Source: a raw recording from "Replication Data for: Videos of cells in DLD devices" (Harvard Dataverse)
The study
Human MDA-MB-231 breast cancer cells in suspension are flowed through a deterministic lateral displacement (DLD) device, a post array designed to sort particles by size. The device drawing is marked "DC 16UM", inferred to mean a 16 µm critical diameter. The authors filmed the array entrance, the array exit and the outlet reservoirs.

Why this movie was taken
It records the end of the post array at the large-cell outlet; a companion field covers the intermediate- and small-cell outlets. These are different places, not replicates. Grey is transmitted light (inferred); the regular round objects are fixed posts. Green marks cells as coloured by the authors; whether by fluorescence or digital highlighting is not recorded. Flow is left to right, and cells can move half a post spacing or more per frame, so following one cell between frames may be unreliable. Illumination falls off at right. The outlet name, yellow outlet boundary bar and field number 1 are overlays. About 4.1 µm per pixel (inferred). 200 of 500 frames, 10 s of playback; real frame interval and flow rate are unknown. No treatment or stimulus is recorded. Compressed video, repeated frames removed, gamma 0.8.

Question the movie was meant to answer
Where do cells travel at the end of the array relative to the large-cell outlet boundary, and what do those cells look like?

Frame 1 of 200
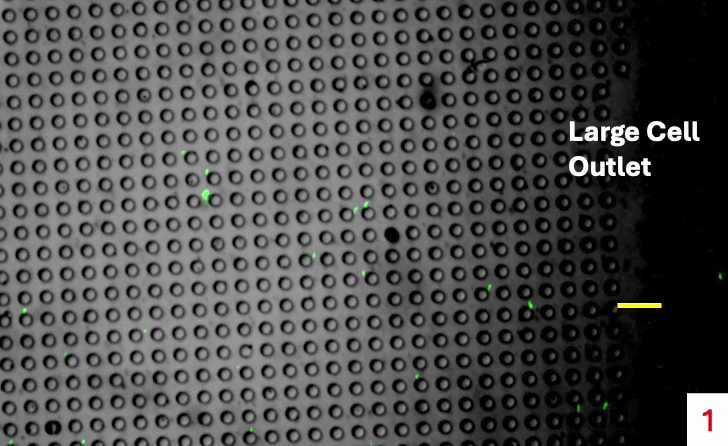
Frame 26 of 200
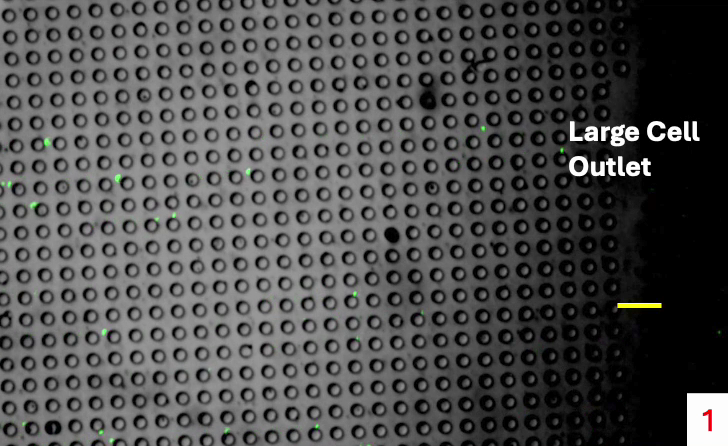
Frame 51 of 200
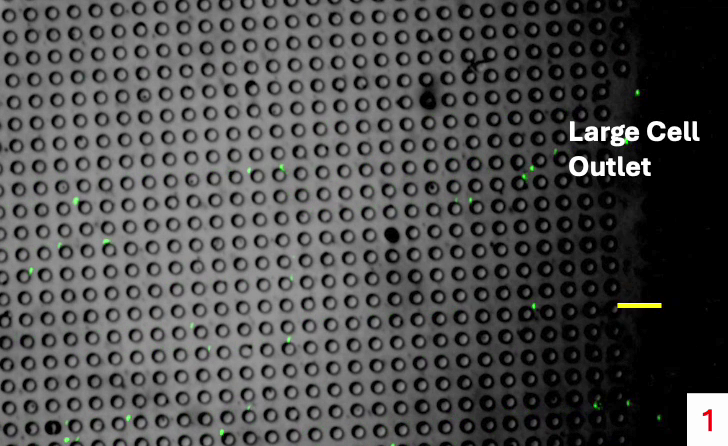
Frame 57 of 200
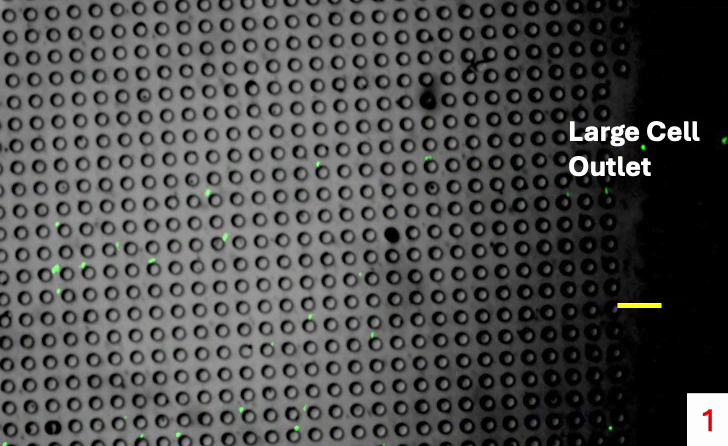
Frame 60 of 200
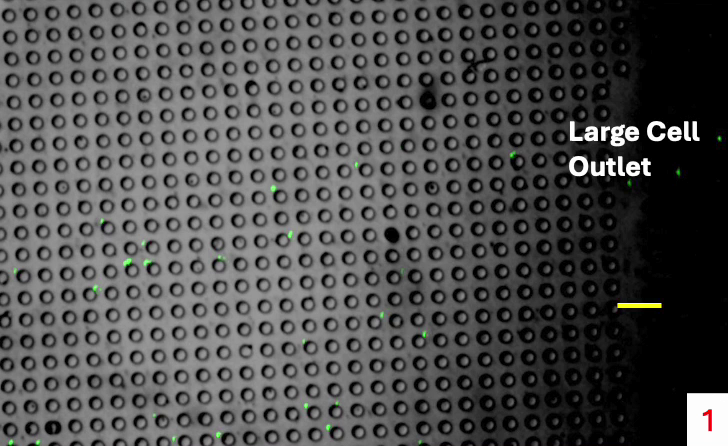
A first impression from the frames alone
Cells speed up, often more than twofold, along parallel lanes where post spacing looks unchanged. Seen: tentative tracks quicken toward the exit in widely separated lanes, for example the broad cell of frames 114-143 and the second broad mark far outside the bar, while both keep the row slope. Established: at steady flow and constant depth, mean fluid speed can double only if the flow's width roughly halves. Inference: the lanes do not visibly converge, so the channel may be shallower downstream (for example if upstream walls bulge under pressure), fluid may converge without carrying the bumped cells sideways, or cells may move into faster depths. Faster flow would raise shear and deformation just before collection.

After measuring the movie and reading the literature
Cells quicken as they stop dipping behind posts
Near the end of this cell sorter, cells that had been dipping into the slow water between neighbouring posts take a straighter path nearer the fast open lane and roughly double their speed, while the few cells already in that lane mostly do not.

What could not be tested comes first: fluid speed, channel height and cell depth were never measured, and the cause of the path change is inferred.

The speed-up is real. Image correlation without tracking and tracked cells agree: 31 of 41 complete tracks at the large-cell exit and 31 of 38 at the other exit more than double their speed, in roughly the last 300 pixels. Synthetic constant-speed cells and shuffled frames do not reproduce it. The second field's exact ratio depends on tracker settings: one setting gives only 1.37.

The reader inferred faster fluid, perhaps from a shallower channel, because lanes seemed to keep the row slope. They do not: main-field cells steepen from 0.054 to 0.073 against rows at 0.0555. Of 119 cells starting beside posts, 103 both shift toward the open corridor and gain more than 1.3-fold. The shift is specific. Directly over posts, height hardly changes; between posts, where cells used to dip into slow water, it rises from 0.21 to 0.37 of a pitch in one field and 0.19 to 0.27 in the other. Cells shifting most gain most.

If the fluid itself doubled, cells already in mid-corridor should double too. None of 16 does; 12 gain less than 1.2-fold. Mid-corridor speed is 29.6 upstream and 29.4 at the exit in main, 26.6 and 27.7 in the other field. Three of 12 in the second field do gain over 1.3-fold. These corridor cells are few, and main's four followed through come from essentially one lane, though neighbours beside posts in that part of the field sped up nearly threefold. Lateral convergence is about zero or slightly diverging.

Several measurements go against a complete explanation. At matched between-post height a gain of 1.5 and 1.3 remains; at matched over-post height nearly twofold remains; and 8 of 13 cells that did not shift still gained over 1.3-fold. A rise in fluid speed up to about 1.2-fold, or movement to faster depths, may contribute.

Could processing make this? Compression and cropping cannot create a position-dependent speed-up at fixed post pitch. But once cells move about one pitch per frame, they are sampled once per post, which blurs averaged heights; the phase-controlled test avoids this for height, while speed there is still averaged over four frames. The 200-frame excerpt is time-stable.

Slow wakes between posts are known (PMC6915452). What is left as new is a counted path change near one device's exit, seen in two fields of it; flow turning by the outlets and any effect on sorting remain untested.

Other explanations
(a) Shallower channel or relaxing bulged roof, so all fluid speeds up: about 10% as main cause. For: residual gain of 1.3-1.5 at matched between-post height, and 8 cells that gain >1.3 without shifting; final speeds converge (CV 0.40 -> 0.12). Against: mid-corridor speed ratio 0.99 and 1.04, upper limits 1.16 and 1.24; 0 of 16 corridor cells doubles. A contribution up to about 1.2-fold is allowed.
(b) Cells moving to faster depths: about 15%. Unmeasurable here. It would spare corridor cells if these were already at mid-depth, but does not by itself predict the sideways shift.
(c) Lateral convergence of fluid: about 3%. Needs dvy/dy of -0.066 per frame (main) and -0.039 (other2); measured -0.0005 (CI -0.0011 to 0.0003) and +0.0036. Cells are imperfect tracers.
(d) Cells riding over post tops: about 2%; 0.2% of 543 exit positions in main lie within 7 px of a post centre against 32% by chance.
(e) Tracking, time surge or image distortion as the source of the speed-up: about 3%.
Remaining ~2%: mixtures or unlisted causes.

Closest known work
Nearest opened: PMC6915452 (passages): velocimetry and simulation in a DLD array; at high Re the wake between successive posts forms lines of strongly decelerated fluid and particles. Same: slow space between posts of a row. Differs: high Re, no change of cell path or speed near the exit. Left as new: only the counted path change and speed-up in the last ~1.2 mm.
PMC12177873 (passages opened): slanted post lattice where particle speed and direction depend on size. Differs: theory, unchanged array, no exit effect.
PMC11506467 (passages opened): side walls disturb streamlines and critical size. Differs: side walls, not array end; no tracked speeds.
PMC6274506 (passages opened): PDMS bulging with obstacles alters flow velocity; relevant to rival (a).
PMC9145823 (abstract only): automated DLD tracking.

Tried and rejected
My first wording, that cells lift off the posts, was narrowed: a phase-controlled test shows height over posts almost unchanged and the dip between posts shallower. Constant-height fluid convergence rejected. A shallow-channel model, in which slow near-floor cells gain more than fast ones, agreed with main's slowest and fastest quartiles (2.92 v 1.66) but predicts faster corridor cells, not seen. The apparent early slowing in correlation (20 to 13) is absent from track medians. The first other2 lattice fit was poor (180 inliers), so its folds were discarded and refitted (593 posts, rms 0.27 px). The first null script crashed because shuffled frames gave no tracks and was rerun.

